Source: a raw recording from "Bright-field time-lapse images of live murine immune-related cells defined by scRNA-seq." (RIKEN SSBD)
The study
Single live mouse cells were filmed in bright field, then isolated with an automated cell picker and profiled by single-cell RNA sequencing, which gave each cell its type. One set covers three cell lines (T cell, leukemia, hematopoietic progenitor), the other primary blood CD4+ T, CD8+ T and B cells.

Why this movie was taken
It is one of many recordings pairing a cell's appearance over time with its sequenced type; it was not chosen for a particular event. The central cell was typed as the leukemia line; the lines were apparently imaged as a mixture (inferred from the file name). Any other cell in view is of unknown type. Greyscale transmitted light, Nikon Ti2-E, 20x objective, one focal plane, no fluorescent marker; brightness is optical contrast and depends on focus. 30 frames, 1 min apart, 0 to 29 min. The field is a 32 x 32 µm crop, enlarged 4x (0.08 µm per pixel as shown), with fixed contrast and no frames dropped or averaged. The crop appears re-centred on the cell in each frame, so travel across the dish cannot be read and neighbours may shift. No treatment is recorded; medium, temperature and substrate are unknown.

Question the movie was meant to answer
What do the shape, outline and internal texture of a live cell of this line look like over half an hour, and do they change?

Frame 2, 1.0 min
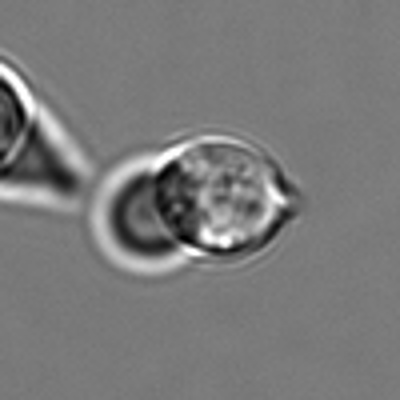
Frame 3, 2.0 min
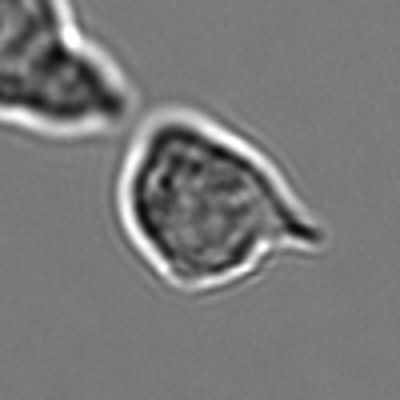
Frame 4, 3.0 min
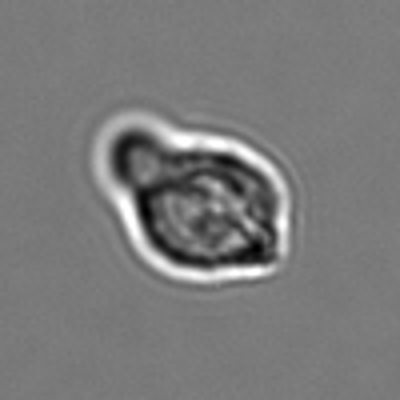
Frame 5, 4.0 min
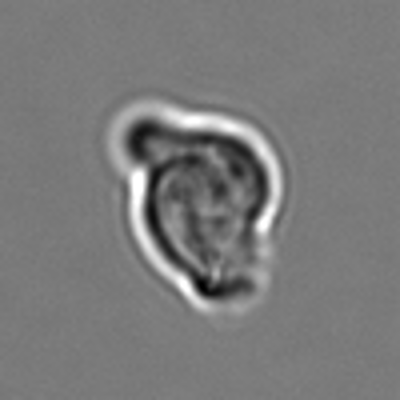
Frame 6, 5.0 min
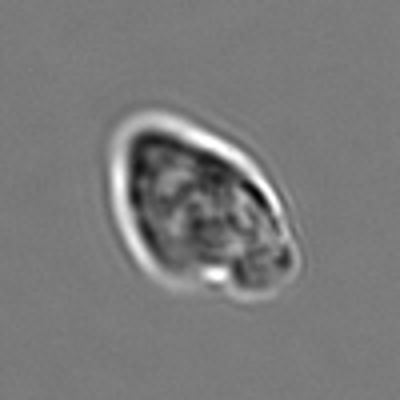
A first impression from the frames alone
The rear keeps one general heading for half an hour while the front is rebuilt many times. In every frame where the smooth knob, cap or narrow pole can be picked out (about 1, 3-11, 13-14, 16-18, 20-28 min), it faces the same half of the compass. This also holds on either side of the near-round frames at 14 and 18 min. Sheets, lobes and wedges at the other end mostly last a minute or two. The notes follow the rear in segments broken at 2, 12, 15 and 19 min. The shared heading across those breaks suggests a single memory of direction lasting the whole recording. In leukocytes, RhoA-ROCK contraction at the rear can sustain such polarity (PMC7073024). A shared external cue, such as flow or a gradient, is the competing explanation. That one rear structure spans the gaps is inference.

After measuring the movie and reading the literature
Cell's rear knob mostly stays on one side
The smooth knob on this leukemia cell stays roughly on one side in 28 of 30 one-minute frames but swings widely, which ordinary slow turning explains at least as well as a half-hour memory of direction.

What would settle the claim cannot be done here: a rear marker, ROCK inhibition, uncropped fields, and finer sampling across the gaps. The test that could be done, comparing models of the heading, does not favour a held direction.

The cell carries a smooth knob or narrow pole at one end and thin ragged sheets, spikes or lobes at the other. This resembles a uropod and a front; because the crop follows the cell, movement cannot confirm it.

On rotated, shuffled frames the knob lay within 90 degrees of its mean heading in 28 of 30. The half-compass statement is broadly right but loose: the knob swings from 191 degrees at 1 min to 21 at 18 min. It averages 126 degrees at 1-11 min, 45 at 13-18 and 98 at 20-28. The frames set aside matter: two smooth poles compete at 12 min, and at 15 min the protruding knob points about 135 degrees away from its neighbours in time.

The front changes form almost every minute, but its direction stays in its own half in 27 of 30 frames, and its concentration is not clearly lower than the rear's. Minute-to-minute swings are larger for the front.

Slow turning fits the rear slightly better than a restoring or fixed heading (AIC 323.6, 325.3, 326.7), with modest power, and reproduces the observed concentration in 37-53% of simulations. Against this, a null using raw steps gives P = 0.008 and the angle change levels off. Marking error can explain the first; the second leaves a preferred heading possible.

Counting the main cell, three of four leukemia cells keep the rear on one side in at least 28 of 30 frames; the fourth reverses between 17 and 18 min. The two steadier cells trail tethers, which could hold the heading mechanically, but so does the cell that reversed. One progenitor cell keeps its knob on one side in 30 of 30, so this is not special to leukemia. The T-line cell shows no clear rear. Mean headings differ between cells, which weakly disfavours a common flow.

Stable rears governed by RhoA/ROCK/myosin II are established in neutrophil-like cells (PMC8595366), and polarity-axis memory in amoebae. The record reports no such analysis. Re-centring cannot rotate the image and nothing was averaged, so the headings are not made by processing. What remains is an ordinary example of cell polarity: the observation partly confirmed, the half-hour memory unsupported.

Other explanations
1. A heading held or restored by the rear itself (RhoA/ROCK/myosin II or ERM memory) for 30 min; about 15%. For: plateau in angle change; 3 of 4 leukemia cells keep one side in at least 28/30 frames. Against: AIC does not prefer it in the main cell; jumps at 12-13 and 15 min; reversal in 13_71. Mechanism untested.
2. External cue (flow, gradient, early neighbour contact); about 5%. For: the pole at 0-2 min faces or touches the upper-left neighbour. Against: mean headings differ: 101 deg here, 268 in 14_70 (same plate number), 162 in 13_85. Same dish and same time are not documented, so this is weak; a local cue is not excluded.
3. Mechanical tether; about 5%. For: tethers visible in all 3 other leukemia cells. Against: none seen in the main cell at high contrast.
4. Selection and excerpting: dropping ambiguous frames and testing against half a compass inflates the claim. It does not create the knob. Re-centring shifts the crop but does not rotate it; no frame averaging or projection. One focal plane and 1-min sampling could hide a rear that vanishes and re-forms.

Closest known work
PMC8595366 (opened passages), the nearest: HL60 neutrophil-like cells in channels; polarity described as relatively stable, strong rears refractory to new input through RhoA/ROCK/myosin II, some cells revert to their original direction. Same: a lasting rear. Differs: biosensors, optogenetics, 1D channels, other cell type. Left as new: only one more example, in a mouse leukemia line in bright field, without mechanism.
PMC7877599 (opened passages): amoeboid memory, about 20 s for pseudopod position and about 2 min for polarity axis (rear myosin), the latter global rather than precise. Differs: mainly Dictyostelium.
PMC7073024 (opened passages): ERM review; RhoA-ROCK at the uropod. General support only. It cites Prentice-Mott 2016 PNAS (directional memory); not found by search, not opened.
PMC2808253 (abstract only): microtubules needed for uropod stability and persistence in T cells.
PMC7010256 (abstract only): some CLL cells polarize spontaneously.

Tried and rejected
Tether in the main cell: none at high contrast. Debris specks as a ruler for travel: too few and changing. Halo vector as objective detector: fails when the cell is off-centre, reports structure in a round cell. Raw-step null (P 0.008) as decisive: steps contain marking error. First AIC fit: degenerate, replaced by a check. Choosing the other pole at 12 and 15 min: R 0.76, same conclusion.

